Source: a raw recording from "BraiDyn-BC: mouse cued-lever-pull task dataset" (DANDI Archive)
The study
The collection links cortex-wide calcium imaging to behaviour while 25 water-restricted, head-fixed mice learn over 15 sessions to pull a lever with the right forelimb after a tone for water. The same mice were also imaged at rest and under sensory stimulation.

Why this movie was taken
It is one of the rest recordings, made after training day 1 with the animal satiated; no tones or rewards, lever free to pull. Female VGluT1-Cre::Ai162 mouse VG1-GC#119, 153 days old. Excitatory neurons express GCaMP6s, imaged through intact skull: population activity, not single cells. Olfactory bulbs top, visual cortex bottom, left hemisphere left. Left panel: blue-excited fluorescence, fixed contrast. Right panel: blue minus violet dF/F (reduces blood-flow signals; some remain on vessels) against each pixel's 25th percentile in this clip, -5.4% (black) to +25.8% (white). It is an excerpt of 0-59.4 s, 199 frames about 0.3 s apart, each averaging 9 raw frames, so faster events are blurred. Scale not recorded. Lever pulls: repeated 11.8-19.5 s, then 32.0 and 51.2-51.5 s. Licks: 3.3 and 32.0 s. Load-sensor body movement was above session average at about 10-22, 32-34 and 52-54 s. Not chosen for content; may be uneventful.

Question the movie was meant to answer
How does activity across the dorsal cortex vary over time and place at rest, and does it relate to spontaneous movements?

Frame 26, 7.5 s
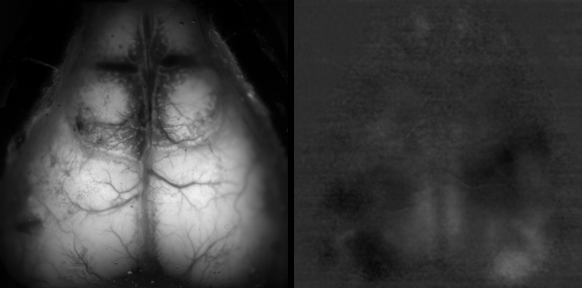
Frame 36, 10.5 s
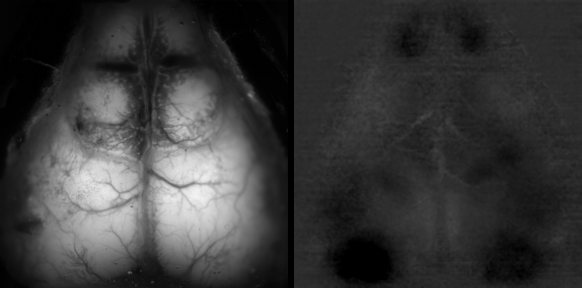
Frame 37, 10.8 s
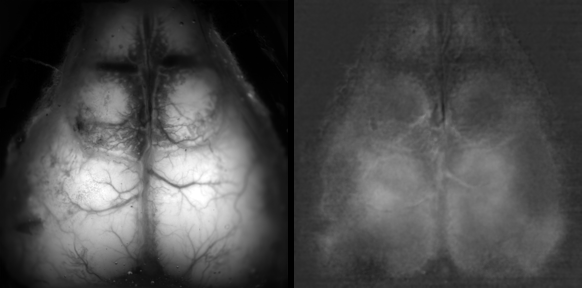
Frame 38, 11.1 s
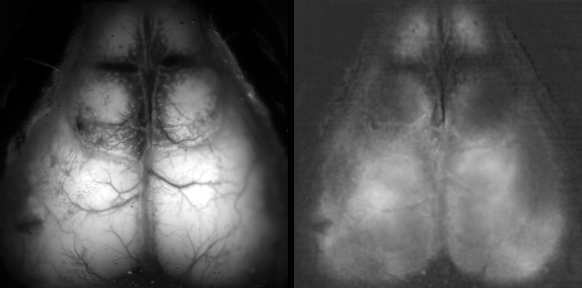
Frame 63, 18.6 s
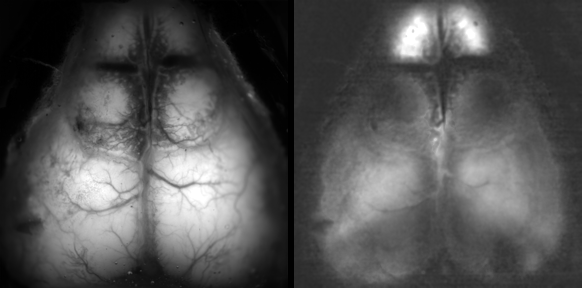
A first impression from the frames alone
Visual cortex of the two hemispheres sometimes moves in opposite directions, with the sign switching. Seen: at 7.5 s the right posterior visual patch is active while the left mirror site is below baseline. At 37.2 s this reverses (left active, right deeply low). At 44.1 s the left is still active and the right is near baseline, and at 57.0 s my notes record the left suppressed shortly after right visual activation. At 29.7 and 39.6-40.8 s both sides rise together. Known: callosal and thalamic links usually make homotopic areas covary, so repeated opposition is less expected. Inference: conjugate eye movements shift one eye nasally and the other temporally, so they could drive the two visual cortices differently with no body movement. Alternating local down-states or a one-sided light source are alternatives. The sign switch argues against a fixed illumination or expression asymmetry.

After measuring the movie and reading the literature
Left and right visual cortex often fluctuate separately
In three of four mice a patch of visual cortex on each side of the brain often brightened or dimmed separately from its mirror twin while most of the cortex stayed symmetric; weaker left-right coupling there is already published, and no general tendency to move in opposite directions was found.

The proposed cause, eye movement, could not be tested: there is no eye trace in these movies, and the authors filmed one eye only. What follows concerns the pattern, not its cause.

At rest, most of the dorsal cortex of this mouse brightens and dims as a mirror image; frontal and parietal mirror sites correlate at 0.95-0.98. One posterior patch, by position in primary visual cortex, follows its twin less closely. The reader's frames are right: at 7.5 and 57.0 s the right is up and the left down, at 37.2 s the reverse, at 44.1 s the left alone is up, and at 29.7 and 39.6-40.5 s both are up. The differences are several percent against off-tissue noise of at most 0.25%, and are reproduced by separate halves of the pixels.

The weak spot recurs in 5 of 6 movies, from 3 of 4 mice (r 0.51-0.65, cortical median 0.92-0.96), and in the same 5 with blue fluorescence alone, so the violet subtraction did not create it, although it enlarges the differences slightly. Nor is it one stretch of the excerpt in the main movie (0.70 and 0.67 in its halves), but in two task movies coupling varied widely between halves (0.31-0.78). Each clip is one minute, and 0.3 s averaging would hide fast lags. The 25th-percentile baseline sets where zero lies, so "below baseline" is relative.

"Opposite directions" is not the general relationship. The sides are positively correlated without lag (0.73). With signals shared with non-visual cortex removed, residuals are positive in 6 of 6 movies, beyond chance in 5. Antiphase frames exceed chance in none, and are fewer than chance in about three, so the two sides are not strictly independent either. That count has little power: opposed pulses of 6% went undetected, whereas the partial correlation fell from 0.43 to -0.06. A few truly opposed events therefore remain possible.

The simplest account is a shared signal plus a larger private part in visual cortex than elsewhere. Lower bilateral correlation in monocular V1 was reported by Shimaoka and colleagues, passive and in a task, focusing on trials without eye movement (PMC6510533). That the patch is monocular V1 is my inference. I found no such comparison in the dataset paper.

For the eye-movement idea: V1 carries saccade signals without vision. Against: neurons of both direction preferences are found there, and head-fixed saccades came about 3 times a minute (PMC9534749), against 26 threshold bouts here, a loose comparison. It may explain a minority of events. The observation is real; it is an instance of something known.

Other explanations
1. Conjugate eye movements drive the two sides oppositely: untested. For: V1 neurons are saccade-direction selective even in TTX-blinded mice (PMC9534749); L-R events occur when still. Against: both direction preferences occur among V1 neurons, so a net sign per hemisphere does not follow; head-fixed saccades there were 3.1 per min against 26 threshold bouts in this minute (bouts are not independent events, so this is a loose comparison); residuals positive in 6 of 6. About 12% as main driver; some contribution is plausible.
2. Push-pull between hemispheres: 0 of 6 movies have negative partial r. About 4%.
3. Blood flow: the pattern is in blue before correction in 5 of 5 movies that show it, and the estimated violet L-R SD is 1.07 against 3.25 for blue. Against my reading: that violet trace is a subtraction of 8-bit panels, its negative correlation with corrected L-R (-0.61) is partly built in, the correction itself enlarges L-R (3.25 to 3.79), and at 37.2 s violet is uneven (left +2.2, right +0.8). Blue also contains blood-flow signal. About 4%.
4. One-sided light or expression: both signs in 6 of 6 movies. A slow left-high offset at about 12-26 s exists and is removed by high-passing. About 2%.
5. Mirror misplacement: explains part; best partner raises r from 0.73 to 0.83 (left seed) or 0.82 (right seed).

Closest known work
PMC6510533 (Shimaoka et al. 2019 eLife; opened). Same: wide-field GCaMP and voltage imaging of both hemispheres in awake mice; ongoing activity largely bilateral, with lower-than-expected bilateral correlation in monocular V1, not significantly different between passive and task. Differs: mainly pre-stimulus intervals in a visual task, focusing on trials without wheel or eye movement; single opposed events of alternating sign are not described in the passages read. What is left as new: only that such events can be picked out singly in this dataset, which follows from the lower correlation.
PMC9534749 (Nature 2022; opened). Same: direction-specific saccade signals in mouse V1. Differs: neuron recordings; opposite responses of the two hemispheres are not in the passages read.
PMC10506534 (saccade-responsive neurons; not opened, abstract only). Mohajerani et al. 2010 seen only as cited in PMC6510533.

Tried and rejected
Duplicates, clipping, off-tissue noise. Better mirror partner and lag: partner closes part of the gap, lag none. Partial correlation and surrogates; the injected-pulse control showed the count too weak to rely on, so the negative rests on partial r. Still against moving: |L-R| 2.53 and 2.37 in the main movie, larger when moving in 2 movies, no consistent direction for r. Blue only, pixel split-half, and clip halves: pattern holds in the same 5 of 6. Searches: only the papers named were relevant.

